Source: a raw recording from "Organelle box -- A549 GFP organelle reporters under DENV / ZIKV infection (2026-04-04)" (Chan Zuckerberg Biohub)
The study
Live A549 human lung adenocarcinoma cells, each well carrying one GFP-tagged organelle marker, were imaged in 3D on a spinning-disk confocal in uninfected, dengue-infected and Zika-infected wells. For this marker there is one well per condition and nine fields per well; fields of a well may overlap and are not independent replicates.

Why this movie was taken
It is one field of the dengue well (D2), part of a systematic collection and not chosen for what it shows. Left: GFP-tagged EDC4, a marker for P-bodies, as a maximum projection that may not span the full cell depth, reduced in size and shown at gamma 0.7 with fixed contrast; the brightest parts can saturate. Right: the same field in label-free phase, reconstructed from brightfield, one plane. Scale 0.352 µm per pixel. There are five frames, at 0, 6, 12, 18 and 24 h after the first; filming began a few hours after virus was added, and the dose is not given. No channel reports which cells are infected. Cells can move, divide or detach unseen between frames. Bleaching, drift and focus are not corrected.

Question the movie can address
Do the EDC4-GFP signal and the cells' appearance change over 24 h in the dengue well, and how does this compare with the uninfected and Zika wells?

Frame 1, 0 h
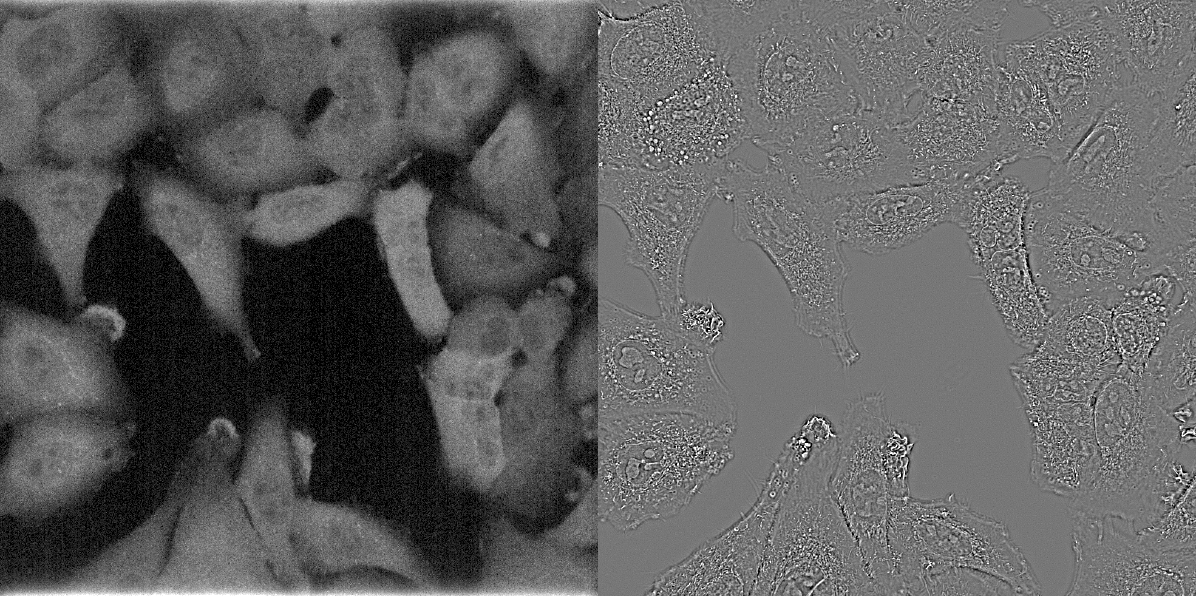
These A549 cells carry GFP on EDC4, a scaffold that helps the decapping enzyme DCP2 and its activator DCP1A remove the 5′ cap from mRNAs, exposing them to the exonuclease XRN1. In other work, part of this machinery gathers with untranslated mRNA in P-bodies, small condensates that exchange with a cytosolic pool. Dengue virus brings in a plus-strand RNA genome that is translated and replicated at ER membranes, and its non-coding sfRNA stalls XRN1. Related flaviviruses reduce P-bodies in some cell types, so the movie asks whether EDC4 redistributes as infection proceeds.

At this first time point, EDC4-GFP is mostly diffuse, with only a few faint candidate puncta. P-bodies may therefore be sparse, or too dim against cytoplasmic haze and noise in this weak projected signal. Nuclei and nucleoli are discernible in many cells, and brightness varies between neighbours, perhaps from expression or cell thickness.

Most cells are spread and adherent around a cell-free gap, and one extends a tapered process into it. An upper-left cell is packed with refractile granules, and several compact, granular bodies at cell margins are probably dying cells or remnants. With filming only hours after virus addition, none of this identifies infection.

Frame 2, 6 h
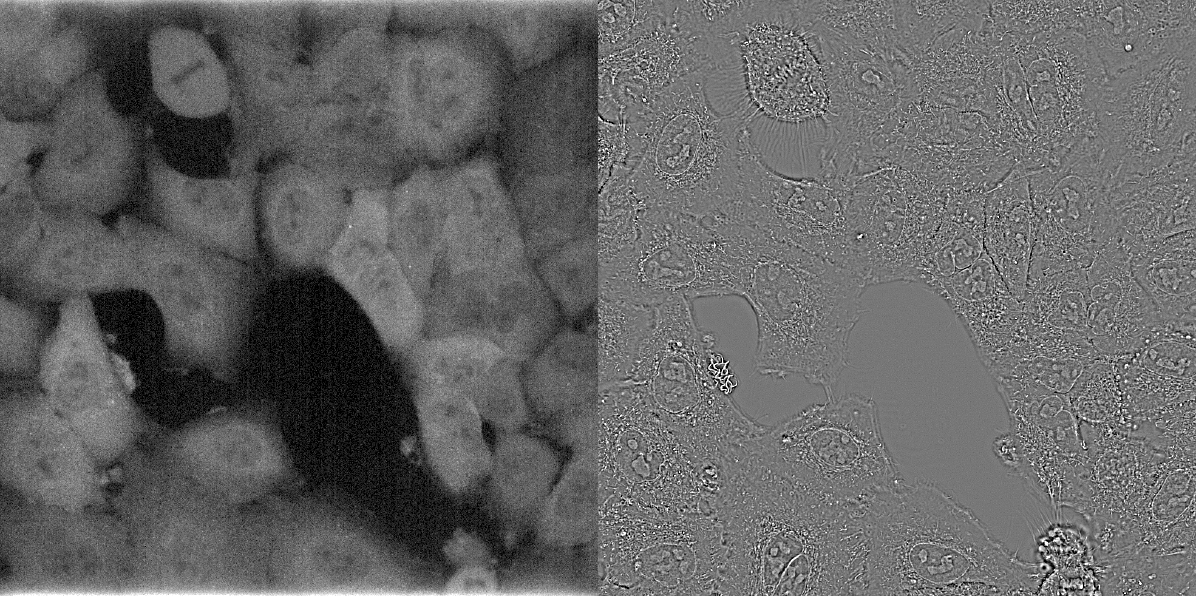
The cells are still growing and moving at 6 h, closing much of the gap by spreading into it. Cells from opposite sides now nearly meet and divide it into smaller openings. Their thin margins are probably actin-driven lamellae, and EDC4-GFP is dim there because little cytoplasm lies under each pixel.

One cell near the upper edge has entered mitosis. It has rounded up but remains tethered by retraction fibres, and a dark bar across its diffuse EDC4-GFP is probably the metaphase plate, where condensed chromosomes exclude the protein. Its brightness can be explained by rounding. P-bodies dissolve in mitosis in other work, but the scarcity of puncta in its neighbours prevents that test here. A second rounded, fibre-tethered body at the lower right has two lobes meeting at a constriction, with blebs on its surface. It may be a cell in cytokinesis, which often blebs at its poles, although two cells rounding up side by side or a dying cell would look similar at the field's edge.

EDC4-GFP otherwise remains mostly diffuse, with a few faint specks, so no P-body change is resolved. The heavily granular cell can no longer be identified confidently.

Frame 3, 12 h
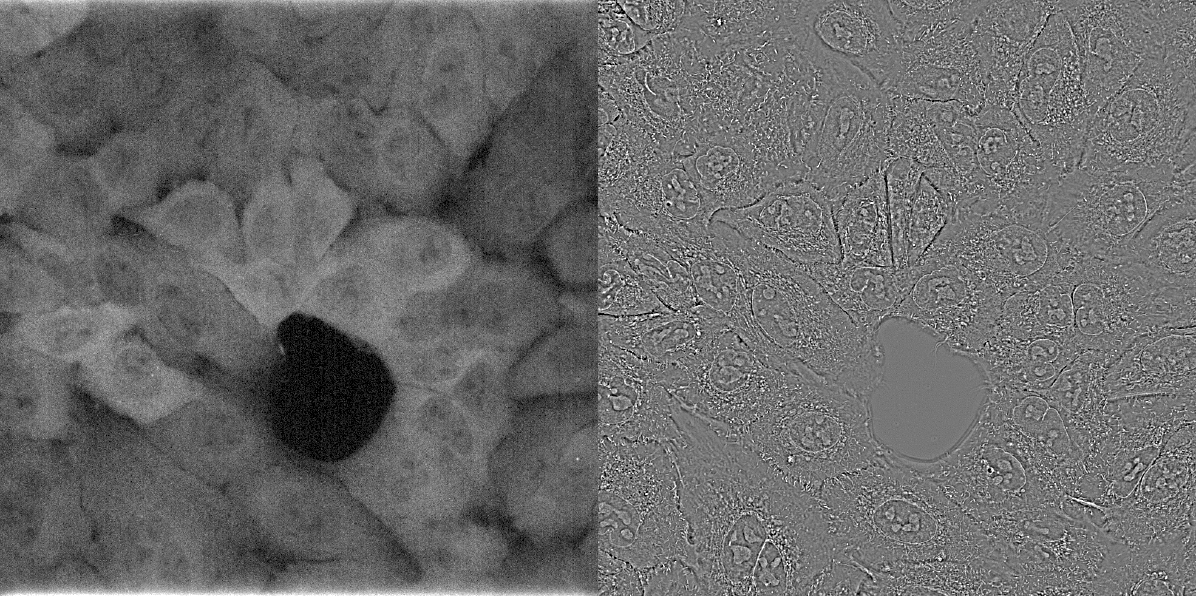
The cells continue closing the sheet: over these 6 h the linked openings have shrunk to one rounded gap, roughly 35 to 45 µm across. EDC4-GFP fades gradually toward its left edge, where thin lamellae are probably crawling in. The smooth, inward-curved margin suggests an edge under tension, though actin cables cannot be seen here.

The metaphase-like cell is no longer rounded, and flat cells with interphase nuclei occupy its area. It probably divided and its daughters respread, but with 6 h between frames they cannot be identified. The rounded lower-right body and the granular bodies at cell margins are also gone; these could have respread, detached or been cleared.

EDC4-GFP remains diffuse, with dimmer nuclei and nucleoli and only isolated specks, one in a bright cell left of the gap. Compact cells above the gap look brighter, perhaps because they are thicker. Neither P-body remodelling nor widespread cell damage is resolved, which does not rule out infection.

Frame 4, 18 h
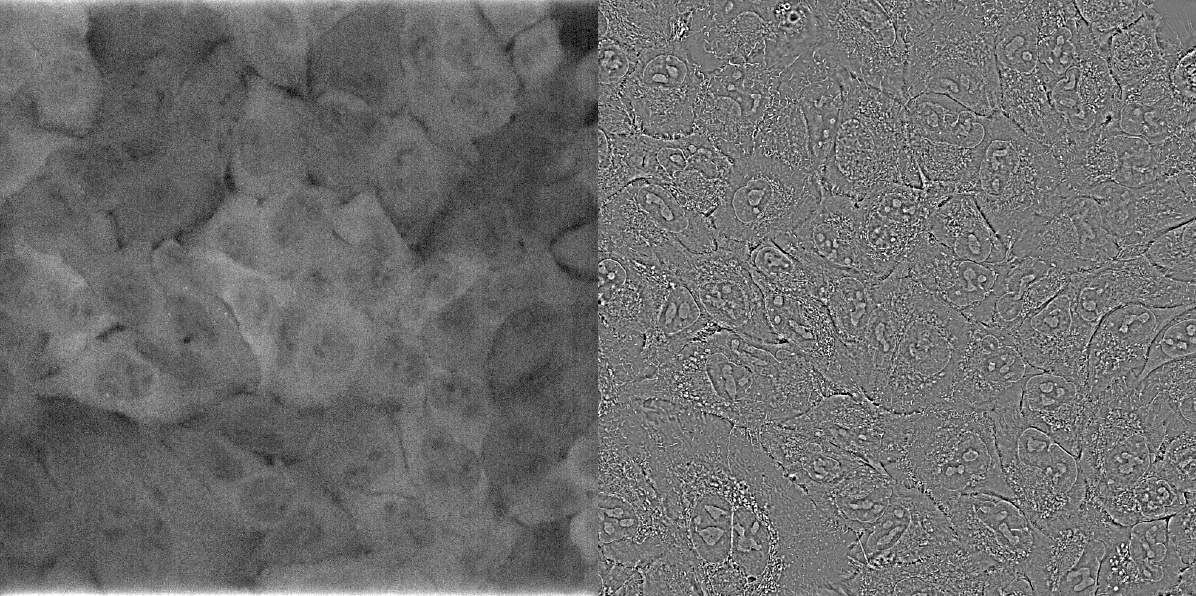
The cells have closed the central gap: the opening, some 40 µm across at 12 h, is now filled. Cell bodies with nuclei occupy its site, so the neighbours moved in bodily rather than only covering it with thin lamellae. Closing it from all sides within 6 h needs margins to advance at least 3 to 4 µm per hour, a modest pace for epithelial cells. A small cell-free patch lies at the upper right corner, crossed by fibres from a rounded cell at the field's edge, which may be in mitosis. Cells around the former gap are still brighter in EDC4-GFP than the rest of the sheet, much as at 12 h, probably because they remain compact and thick. Typical cell brightness has not fallen, so bleaching does not dominate.

EDC4-GFP remains diffuse in the cytoplasm and dimmer in nuclei, with only isolated faint specks, so neither assembly nor loss of P-bodies is resolved. In the lower left, a broad, flat cell appears to have two nuclei. The same pair, pressed together along a straight border, can be followed back to 0 h at the field's lower edge, so it formed before filming. It is now ringed by more prominent granules, which could be lipid droplets or vesicles, but one such cell is not evidence of dengue. The sheet's continued closure argues against widespread cell killing so far.

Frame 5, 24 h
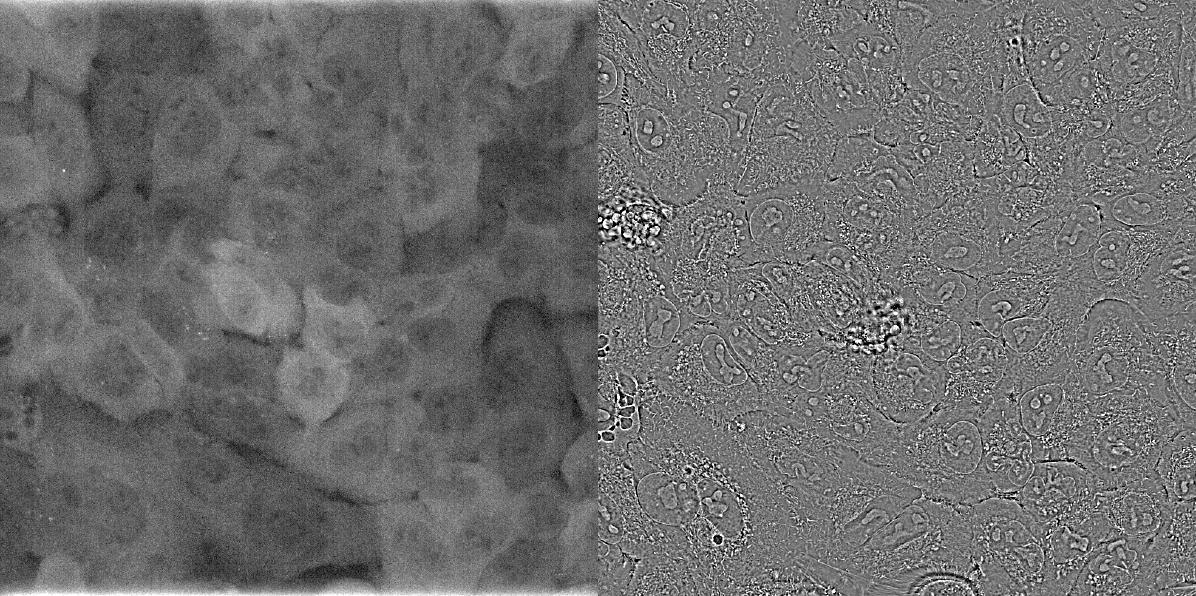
A few cells now appear to be dying within an otherwise intact sheet. Two clusters of round, blebbed fragments have appeared, one near the left edge and one at the centre, resembling apoptotic bodies, though debris that drifted in could look the same. Neither glows with concentrated EDC4-GFP. Compact, brighter cells border the central cluster; they may be thicker, having contracted or crowded around it. Another left-edge cell contains large vacuoles that exclude EDC4-GFP, which could be swollen endosomes, dilated ER or early degeneration. A rounded, fibre-tethered cell at the lower edge may be dividing.

The binucleate cell survives. Among its granules are two larger round bodies, the bigger about 3 µm wide, with dark interiors and bright rims. They resemble the left-edge vacuoles more than the bright granules, so they are more probably fluid-filled vacuoles than lipid droplets, although defocus can reverse contrast. EDC4-GFP remains mostly diffuse, but small groups of clearer specks appear in a few cells left of centre. These may be P-bodies, though focus could make them visible. Uninfected cells show similar or stronger puncta in scattered cells, so the specks do not point to dengue.

Dengue can kill cells on this timescale, but so can crowding or ordinary turnover. Comparable large fragment clusters occur at this time in another dengue field and in Zika fields, but not in two uninfected fields, whose sheets are still less closed. That fits virus-related death without separating it from density or a difference between wells.

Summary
EDC4 is a scaffold that helps DCP2 and DCP1A remove mRNA caps, and part of this machinery can gather in P-bodies. In this field, EDC4-GFP stayed mostly diffuse in the cytoplasm, dimmer in nuclei, with only sparse specks from 0 to 24 h. The clearest activity was growth and spreading. At 0 h the cells surrounded a large gap. By 6 h they had narrowed and divided it, by 12 h one opening of about 35 to 45 µm remained, and by 18 h cell bodies filled its site. One cell was rounded in apparent metaphase at 6 h and gone from that state by 12 h, so it probably divided. A cell with paired nuclei, traceable from 0 h, collected more prominent granules by 18 h and larger, vacuole-like bodies by 24 h. At 24 h two clusters of blebbed fragments and a vacuolated cell appeared, suggesting local death or stress in a sheet that otherwise remained intact.

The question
This movie answers partly. Cell appearance clearly changed: the central gap closed between 0 and 18 h, and fragment clusters and large vacuoles appeared at 24 h. EDC4-GFP showed no resolved loss or widespread assembly of P-bodies. A few clearer specks at 24 h could be P-bodies, but focus or projection could explain them. Typical cell brightness rose slightly as the sheet thickened and closed, so it is not a measure of EDC4 amount.

Compared with two uninfected, two Zika and one further dengue field, EDC4-GFP shows no consistent difference. All three wells contain a mostly diffuse majority and, in some fields, rare cells with bright puncta, and puncta counts at 24 h overlap between conditions. Cell appearance differs more. Large fragment clusters covered roughly 1% of both dengue fields and 1.5% of both Zika fields at 24 h, but almost none of the uninfected fields, and a Zika field also had cells with large vacuoles. Gap closure was not slowed in the infected wells; the uninfected fields started sparser and still had openings at 24 h. With one well per condition, possibly overlapping fields, unequal density and no infection marker, the fragments fit a viral effect but cannot be assigned to it.

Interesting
The cell with two nuclei stayed intact throughout while its granules became more prominent and dark-centred bodies appeared. Failed cytokinesis or cell fusion before filming could give two nuclei. The dark-centred bodies look more like vacuoles than lipid droplets, but the small bright granules may be lipid, whose metabolism dengue alters in other work. I am fairly confident of the paired nuclei, but not of any viral link. More frequent imaging, a neutral-lipid dye and viral NS3 staining would test this.

Large vacuoles that exclude EDC4-GFP filled a left-edge cell at 24 h. They could be swollen endosomes, dilated ER or early degeneration. The vacuoles are clear, their origin is not. LAMP1 and ER markers, with viral staining, would separate these.

EDC4-GFP puncta are a property of few cells, with or without virus. In uninfected, dengue and Zika wells, occasional cells carry many bright puncta in dim cytoplasm from the first frame, so this reporter can form them, while most neighbours show none. Such cells may differ in expression level, translation or stress; the cause is a guess. In other work dengue-infected A549 cells move XRN1 to sites marked by viral NS3 [PMC5309953], so co-staining DCP1A, XRN1 and NS3 in full-depth stacks would show whether the puncta are P-bodies and whether infection changes them.

